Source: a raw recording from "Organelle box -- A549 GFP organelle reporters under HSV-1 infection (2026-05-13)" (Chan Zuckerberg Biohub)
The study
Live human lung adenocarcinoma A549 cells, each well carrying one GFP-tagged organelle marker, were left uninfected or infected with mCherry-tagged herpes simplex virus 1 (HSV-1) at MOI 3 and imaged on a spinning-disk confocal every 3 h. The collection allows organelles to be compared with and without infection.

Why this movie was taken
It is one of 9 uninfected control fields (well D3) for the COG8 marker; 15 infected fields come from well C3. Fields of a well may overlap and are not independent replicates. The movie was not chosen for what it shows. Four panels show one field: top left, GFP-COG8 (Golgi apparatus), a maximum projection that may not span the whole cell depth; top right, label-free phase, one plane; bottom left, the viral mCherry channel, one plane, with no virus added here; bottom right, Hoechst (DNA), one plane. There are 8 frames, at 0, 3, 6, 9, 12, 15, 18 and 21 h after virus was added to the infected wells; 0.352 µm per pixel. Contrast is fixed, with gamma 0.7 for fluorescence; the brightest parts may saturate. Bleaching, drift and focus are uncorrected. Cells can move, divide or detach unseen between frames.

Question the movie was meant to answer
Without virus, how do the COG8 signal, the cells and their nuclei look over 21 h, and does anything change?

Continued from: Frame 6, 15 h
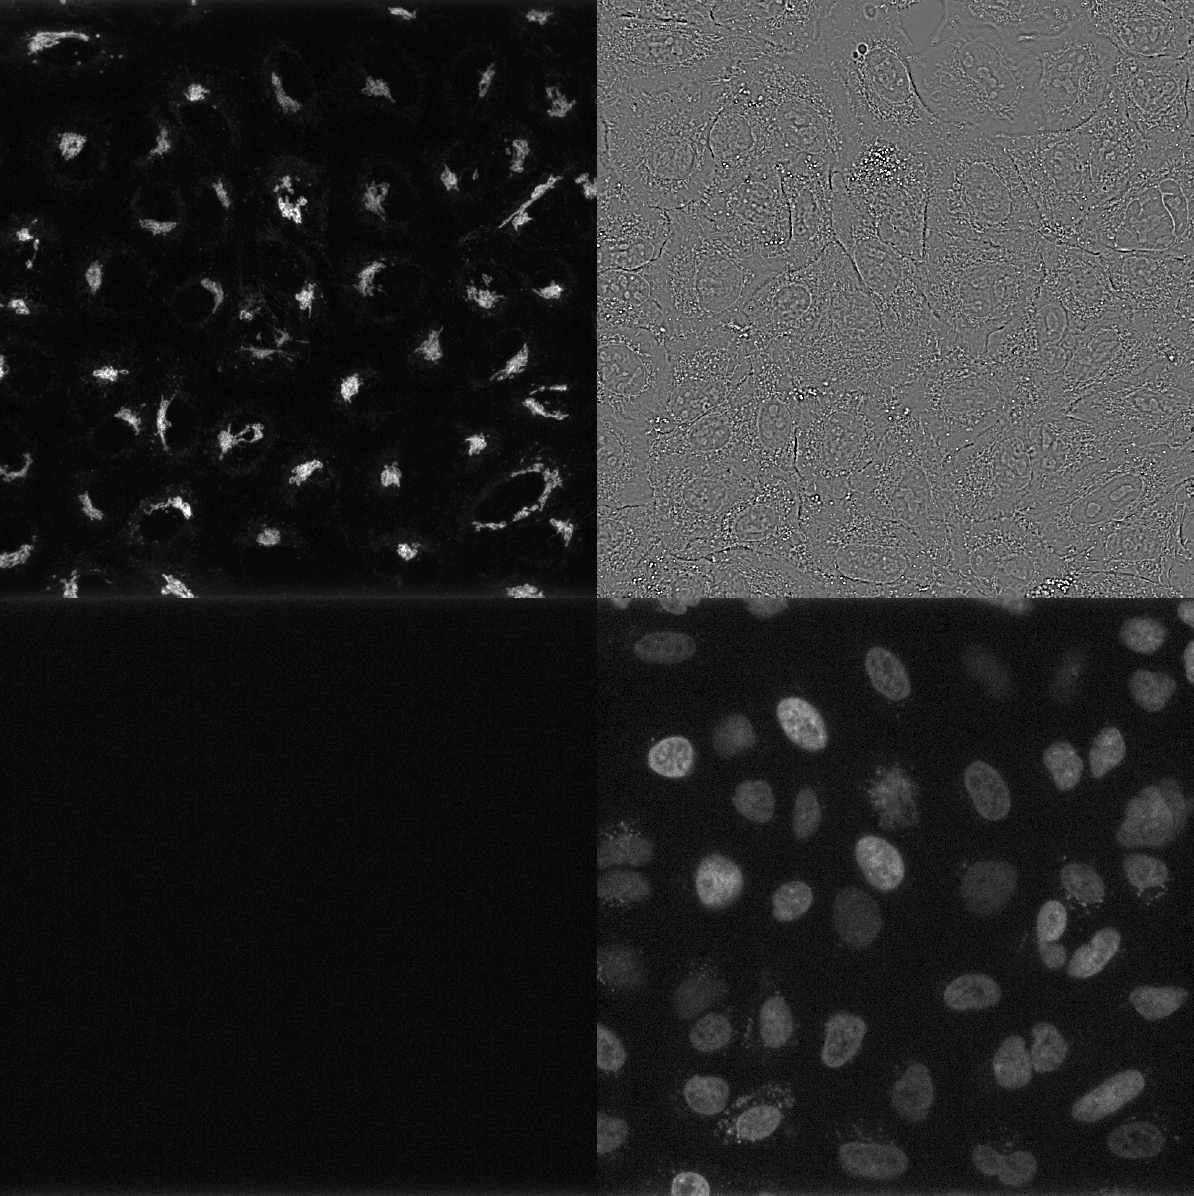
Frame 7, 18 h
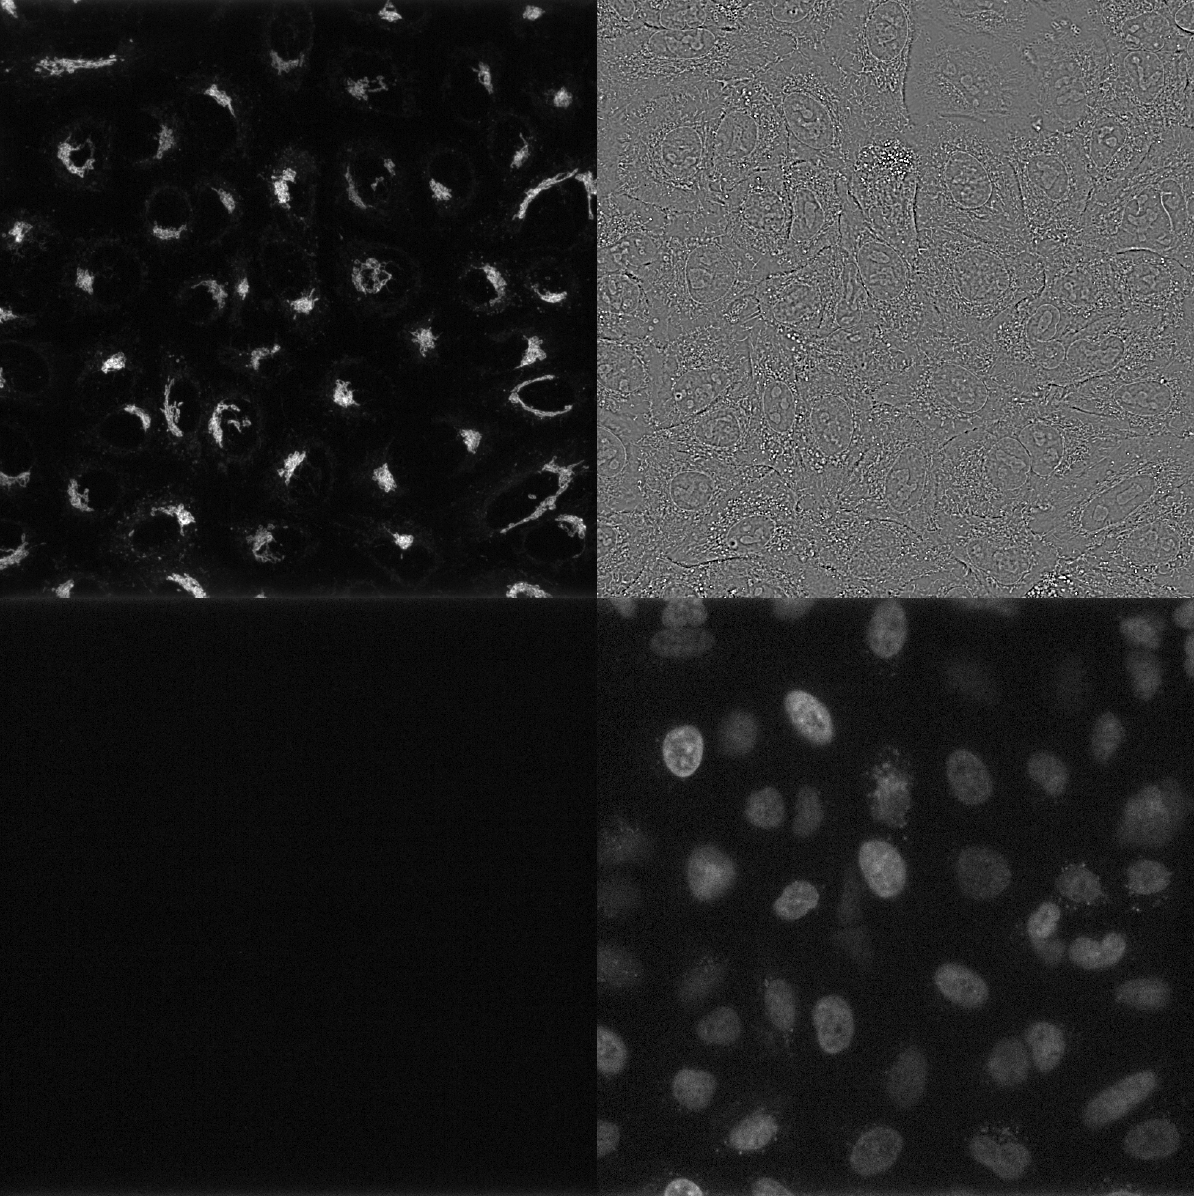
The central cell with the loosened Golgi has probably divided between frames: its single large, dim nucleus has given way to two small, dim ones, and its thin COG8 strands to two compact patches, one near each nucleus. That outcome favours the loosening as an early step of division. In other mammalian cells, the ribbon is unlinked into stacks in G2, and blocking this step holds cells in G2 [PMC9263219].

Several undivided cells now show a similar opening. Two right of centre have COG8 arcs or a ring around nuclei that are smooth in Hoechst, and two lower cells have loosened ribbons, which could be G2 unlinking or ordinary ribbon movement. The bright upper-left nucleus has not yet divided, but its chromatin is more coarsely textured and its COG8 has opened into a ring, so it could still be approaching mitosis.

The metaphase cell's daughters have drawn in their trailing Golgi fragments. The granular cell's nucleus remains undivided beside compact COG8; Hoechst specks extend into its granular cytoplasm, so its apparent clumps are probably dye-filled vesicles at least in part. The last open gap in view has closed, leaving a continuous sheet. The viral channel stays empty.

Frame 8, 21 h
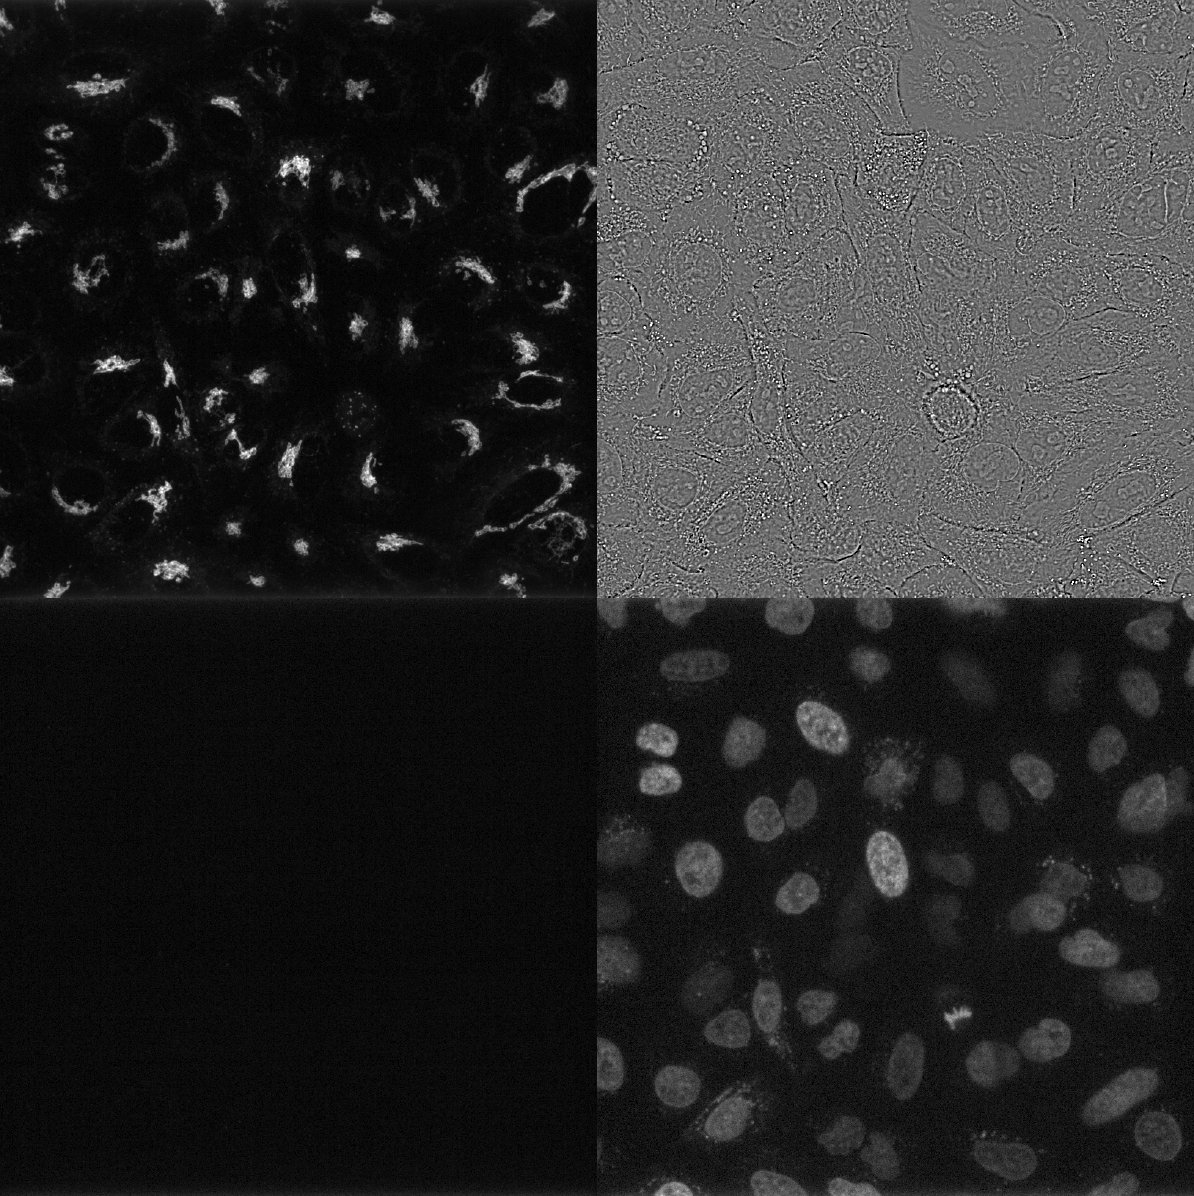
The 21 h cells support the idea that several opened Golgi marked cells preparing to divide. Both cells right of centre with COG8 arcs or a ring around smooth nuclei have probably divided between frames, each replaced by two small nuclei with separate COG8 patches. The bright upper-left cell has also become two close, bright nuclei with small COG8 fragments still between their Golgi, as just after mitosis. Two lower cells with loose COG8 likewise gave way to pairs, supporting G2 unlinking.

The link is not strict. At the top edge, a cell whose COG8 was a single crescent at 18 h has also become two, with Golgi pieces strung between them. A cell below centre whose COG8 was compact at 18 h is now rounded in late prometaphase or metaphase, with a jagged chromosome bar and COG8 dispersed into faint spots, so unlinking and dispersal can both fit within 3 h. Conversely, near the right edge, long COG8 loops still surround cells that have not visibly divided; in one of them the nuclear outline looks folded or doubled.

The granular cell's nucleus remains undivided beside bright COG8. With the viral channel empty, these uninfected cells keep proliferating, and their Golgi dispersal is reversible and tied to mitosis.

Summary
These A549 cells grew, divided and filled their gaps over 21 h while keeping a working Golgi pattern. In interphase, COG8 marked a juxtanuclear Golgi, either a compact knot or a ribbon curving around the nucleus. From other work, COG tethers recycling vesicles there, and dynein gathers the stacks near the centrosome. Visible nuclei rose from roughly 35 to 60, through probable divisions in every interval and perhaps some movement into view. Open space fell from about 16% of the field to 4% at 9 h, when the central gap had closed, and to none by 18 h.

Mitosis produced the largest Golgi change. A metaphase cell at 12 h had COG8 scattered as spots; by 15 h its two daughters each had a juxtanuclear patch. A second mitotic cell showed the same dispersal at 21 h. Several ribbons opened before probable division, fitting G2 unlinking known from other mammalian cells [PMC9263219]. One granule-filled cell with a clumped Hoechst pattern never divided, yet its COG8 stayed clustered, changing between rings and patches.

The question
The movie answers this partly to clearly. Without virus, COG8 stays on a juxtanuclear Golgi in nearly all interphase cells at every time, its shape varying from cell to cell, with no field-wide scattering. The Golgi signal does dim, by about 30% in mean brightness, mostly by 9 h. Two other uninfected fields of the well dim equally, so bleaching, focus or sharing of the marker between daughters are all possible, and loss of COG8 from the Golgi is not shown. Nuclei stay mostly smooth ovals and multiply, the sheet grows denser, and the viral channel stays at background. The 0, 6 and 21 h frames show this; 12, 15 and 21 h show mitotic dispersal and recovery. Most divisions fell between frames and are inferred from paired nuclei. One field, with no focus or bleaching correction, cannot give COG8 amounts, and this movie alone cannot show what infection changes; in one infected field of the same set, COG8 broke into scattered spots by 12 h and dimmed by over 60% by 21 h.

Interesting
1. Golgi opening before obvious chromatin condensation. Loosened COG8 surrounded nuclei smooth in Hoechst in a central cell at 15 h and in others at 18 h, before probable division; five of the six cells that divided between 18 and 21 h had opened ribbons. It may mark G2, although faint nucleoli in some leave the start of prophase possible. Moderate confidence, since other cells opened without dividing. Test: image every 5–10 min with a FUCCI cell-cycle reporter and track each cell.

2. Long-lived perinuclear loops. A lower-right cell kept one undivided nucleus for all 21 h while its COG8 lengthened from a short ribbon into a loop that lasted from 12 to 21 h. This could be G2 delay, polyploidy or simply a spread cell shape. The persistence is fairly sure; the cause is not. Test: measure DNA content, centrosome number and cyclin B1, then follow the cell longer.

3. The granular, undivided cell and cytoplasmic Hoechst specks. Specks also surround other nuclei, and in the 12 h metaphase cell they lay off the chromosome bar, so they need not be clumped nuclear chromatin. They could be dye or autofluorescence in lysosomes or in the multilamellar bodies that A549 cells can form in long culture [PMC5085087], micronuclei or mitochondrial DNA; mitotic slippage in the granular cell is now the less likely reading. Low confidence in what they are. Test: co-stain lamin, LAMP1 and a mitochondrial marker, take z-stacks, and compare with a no-Hoechst control using histone-tagged cells.

